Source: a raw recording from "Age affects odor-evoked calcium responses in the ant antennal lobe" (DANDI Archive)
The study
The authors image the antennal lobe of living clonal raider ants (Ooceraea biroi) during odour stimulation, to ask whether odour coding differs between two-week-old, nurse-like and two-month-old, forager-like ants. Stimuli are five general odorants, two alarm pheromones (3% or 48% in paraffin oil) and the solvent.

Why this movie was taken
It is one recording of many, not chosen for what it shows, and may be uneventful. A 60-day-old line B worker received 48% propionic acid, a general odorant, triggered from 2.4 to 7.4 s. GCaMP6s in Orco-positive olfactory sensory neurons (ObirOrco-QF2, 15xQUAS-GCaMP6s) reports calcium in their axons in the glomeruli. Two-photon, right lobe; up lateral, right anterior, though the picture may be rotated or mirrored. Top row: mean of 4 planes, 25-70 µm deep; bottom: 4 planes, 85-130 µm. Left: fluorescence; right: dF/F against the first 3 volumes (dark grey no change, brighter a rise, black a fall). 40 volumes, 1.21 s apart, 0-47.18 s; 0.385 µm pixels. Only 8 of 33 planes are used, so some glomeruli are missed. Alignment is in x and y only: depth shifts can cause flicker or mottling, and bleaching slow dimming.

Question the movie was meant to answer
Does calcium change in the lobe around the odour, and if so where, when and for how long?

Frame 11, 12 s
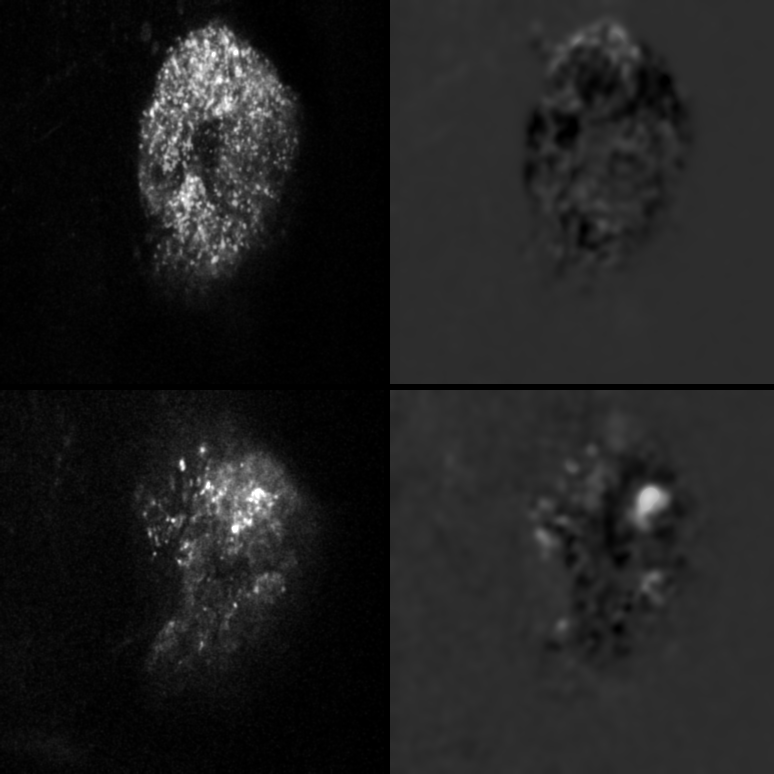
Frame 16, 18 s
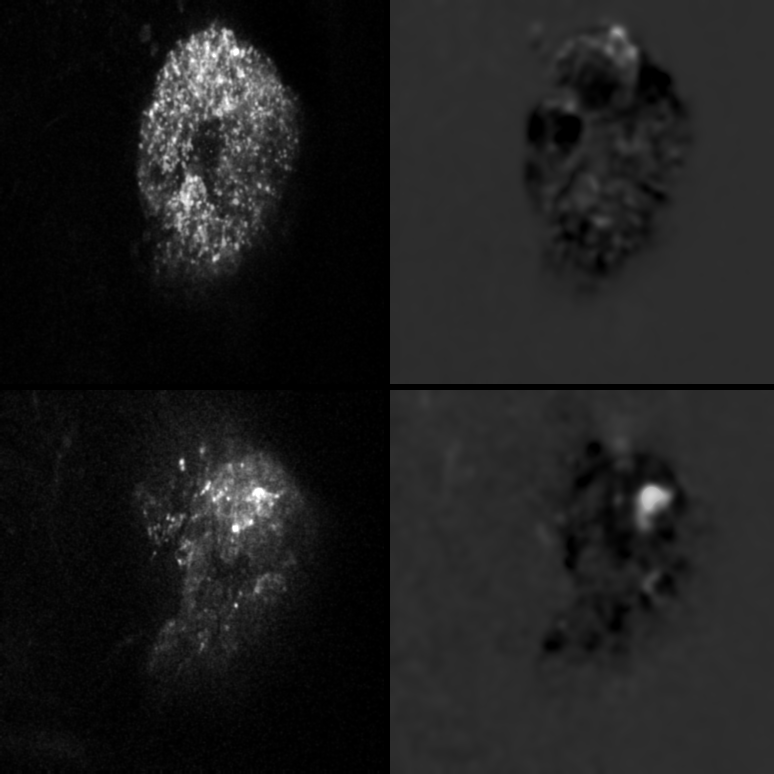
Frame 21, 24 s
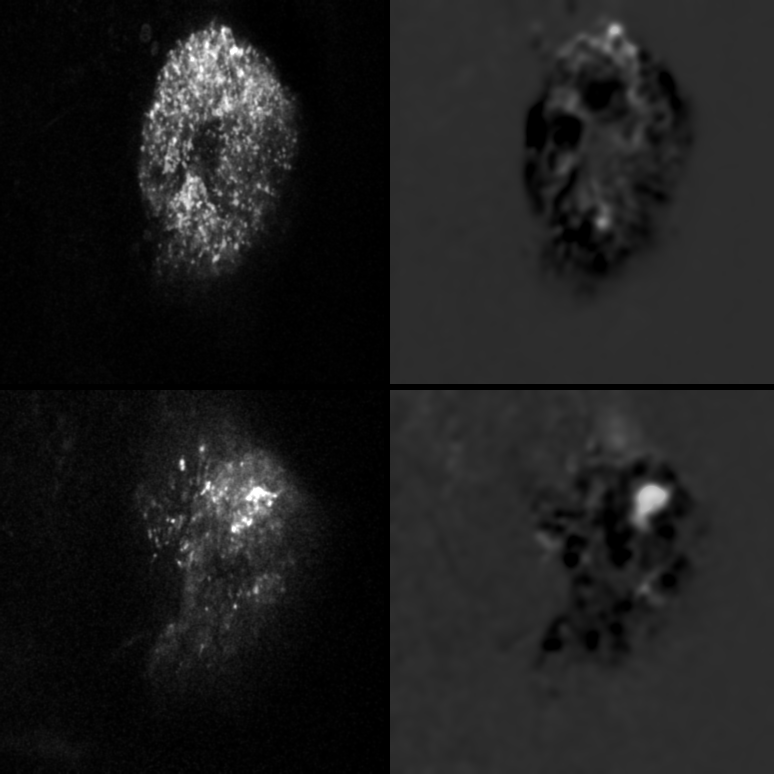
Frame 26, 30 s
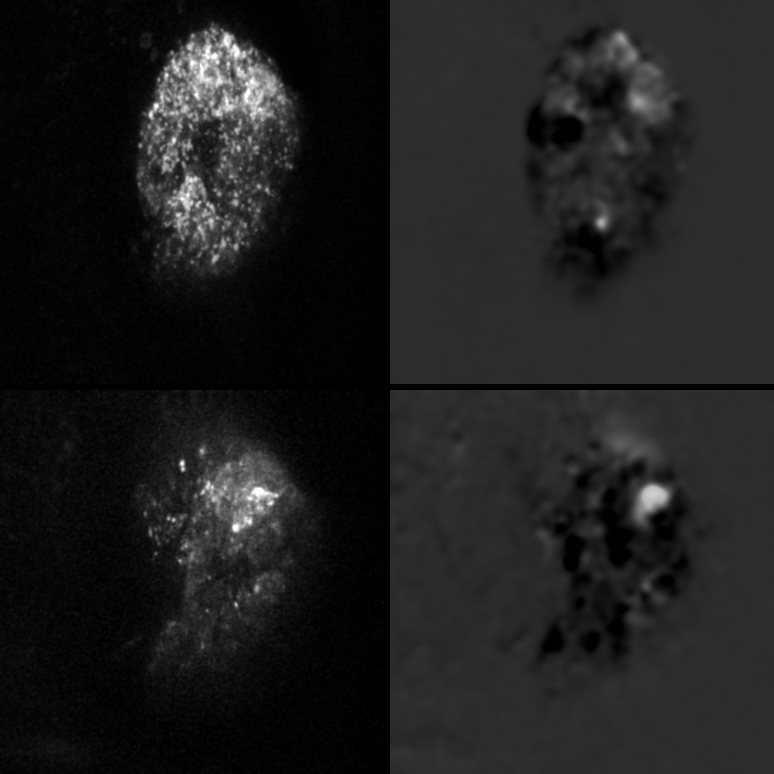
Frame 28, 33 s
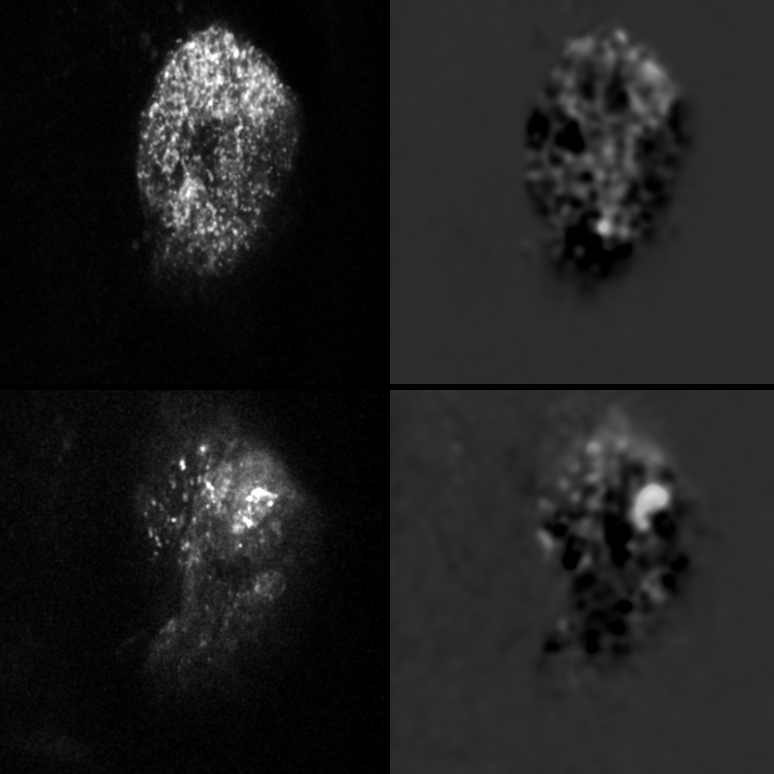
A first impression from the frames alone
A shallow group of sensory axons falls below baseline, then rises about 20 s after the odour and is still high at the end. Seen: this area darkens from about 10-12 s, turns upward after 21 s, crosses baseline at about 25-27 s, and becomes a full rounded patch by 36-40 s, also brighter in raw fluorescence. It keeps its level at 31-35 s, when the plane seems to shift, and sharpens when the plane returns. Inference: the terminals are inhibited and then released, or the neurons rebound after direct odour inhibition. Alternatively, the receptor is blocked at high odour concentration and opens as the odour clears. That last idea predicts a shorter delay at low dose. The notes report a similar late rise in other propionic acid recordings but not with an alarm pheromone.

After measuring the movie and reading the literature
Late, lasting axon signal after propionic acid
In four of four recordings from at least two ants, the smell-neuron endings in one fixed spot of the brain brightened only 8 to 14 seconds after a five-second puff of propionic acid was switched off, and were still brighter than at the start when filming ended.

What could not be tested comes first: no solvent, low-dose or red-channel recording was available, and only means of four planes could be seen. The cause is therefore open.

What is seen is a slow, local brightening of smell-neuron endings. In this ant a patch about 16 µm across in the shallow anterior-lateral lobe dims by up to 19% after the propionic acid puff, turns upward at about 19 s, passes its starting level at about 25 s and ends about 50% above it. The rest of the lobe stays within 0 to -10%.

The rise repeats in 4 of 4 propionic acid recordings, from at least two 60-day-old ants. A search of the whole shallow lobe, told nothing about position, finds almost the same relative spot each time. It is absent in the one 3-hexanone movie and in the one alarm pheromone movie, which is from this same ant and shows a lasting fall there. Two movies are thin evidence for selectivity. In the same ant's second trial the rise slips from its peak, though it stays above baseline.

Averaging four planes 15 µm apart can turn depth drift into brightening. Drift is present, the signal follows texture closely in some movies, and the alarm movie shows a +0.48 rim brightening that is probably drift. Against drift as the sole cause, frames with similar surrounding texture still differ by 41-94% in all four movies, though the matches are imperfect. A deep responding spot lies under the patch in this ant and may add a step; the other subjects' strongest deep responders lie elsewhere. All 40 volumes were used, so excerpting is not a concern. I put a real calcium change at 80%.

The fall is less secure. It precedes the rise in 3 of 4, is missing before the largest rise, and in two movies is no deeper than changes elsewhere. The alarm pheromone gives a fall without a rise. Inhibition followed by rebound is therefore only one option, level with delayed excitation as a blocking dose clears.

The source paper mentions a very small negative deflection in two glomeruli of young ants, and its peak maps end before this rise. The nearest paper I opened, PMC5960692, reports that propanoic acid gives negative responses in fly receptor axons, sometimes followed by positive off responses. What is left as new is the fixed place in an ant, the 8-14 s delay after valve closing, and a rise still present at 47 s. Solvent and 3% trials, all 33 planes with depth alignment, and longer recordings would decide it.

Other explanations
1. Depth drift through the 4-plane average. For: texture changes in every movie; ROI signal follows texture in rec_16041292 (r -0.88; steps -0.91) and rec_16043470 (r -0.87; steps -0.32), and steps do in rec_16047100 (r -0.86, which includes two motion frames); the alarm movie, without any late rise at this spot, has a +0.48 brightening at the lateral rim, probably drift, so drift can be this large. Against: +41 to +94% between texture-matched frames in 4 of 4 movies, although matches are only r 0.80-0.88; same place in 4 of 4; opposite sign in the same ant with alarm pheromone. Sole cause about 12%; adds to amplitude about 60%.
2. Deep responding spot moving up into the shallow planes. For: same column in this ant ((106,260) against (96,260)), and changes are anticorrelated (r -0.44, -0.66). Against: shallow rise to +0.27 while the deep spot holds at 1.1-1.3; the other two movies' strongest deep responders lie elsewhere. Sole cause about 4%.
3. Receptor or spike block at high dose, opening as odour clears (a cause of a real rise). For: delay, 48% dose. Against: no initial excitation seen at 1.2 s sampling. 3% untested. About 28% overall.
4. Spontaneous change or carry-over between trials. For: patch baseline differs between trials (1.37, 1.44, 1.73), highest before the alarm trial; order unknown. Against: 4 of 4 rises at similar latency. About 3%; may explain the alarm-trial fall.
5. Bleaching or pH effect on GCaMP. Against: bleaching cannot give a local rise; acid at the antenna should not alter one region alone. About 1%.

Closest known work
PMC5960692 (opened): closest. Drosophila Orco-Gal4 receptor axons; acetic and propanoic acid gave negative responses in some glomeruli during the stimulus, 'sometimes followed by positive off responses'; off responses were a large class (median 44%) in axons. Same: compound, cell compartment, sign sequence. Differs: fly, 1:200 dilution, 10 s stimulus, positive responses mostly back at baseline within 20 s. Left as new: the ant, one fixed place, an upturn 8-14 s after valve closing, and a rise still present at 47 s in 4 of 4.
PMC5696509 (opened): fly OSN calcium, fast and slow; biphasic responses always excitatory first, never the inverse, over a few seconds.
PMC5676773 (opened; abstract in search): odour lowers constitutive receptor activity in fly OSNs; no rebound passage found.
PMC11265976 (opened): same data, no late rise found.
PMC13066794 (not opened, abstract): post-odour off ensembles in locust antennal lobe and mouse bulb.

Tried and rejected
- Fall and rise as a fixed pair: rejected, no fall in rec_16043470 (minimum +0.04).
- The fall as evidence of propionic-acid inhibition: weakened; near or within variation elsewhere, and the patch also falls 0.28 with the alarm pheromone.
- A constant high plateau: not general; in rec_16041292 the relative rise peaks at +0.54 and slips to +0.30 to +0.44.
- Drift, and upward motion of the deep spot, as sole causes: judged unlikely, not excluded.
- ROI chosen on its own outcome: answered by using the main ROI on the same ant's second trial (late +0.30 to +0.54), by a normalised position averaged from the four propionic acid ROIs, so not independent of them (late +0.50, +0.31, +0.59, +0.28; alarm -0.23; 3-hexanone +0.01), and by the blind search.
- Depolarization-block papers: checks found no direct match.
- Not run: matching depth across trials with the alarm movie; the call limit was reached.

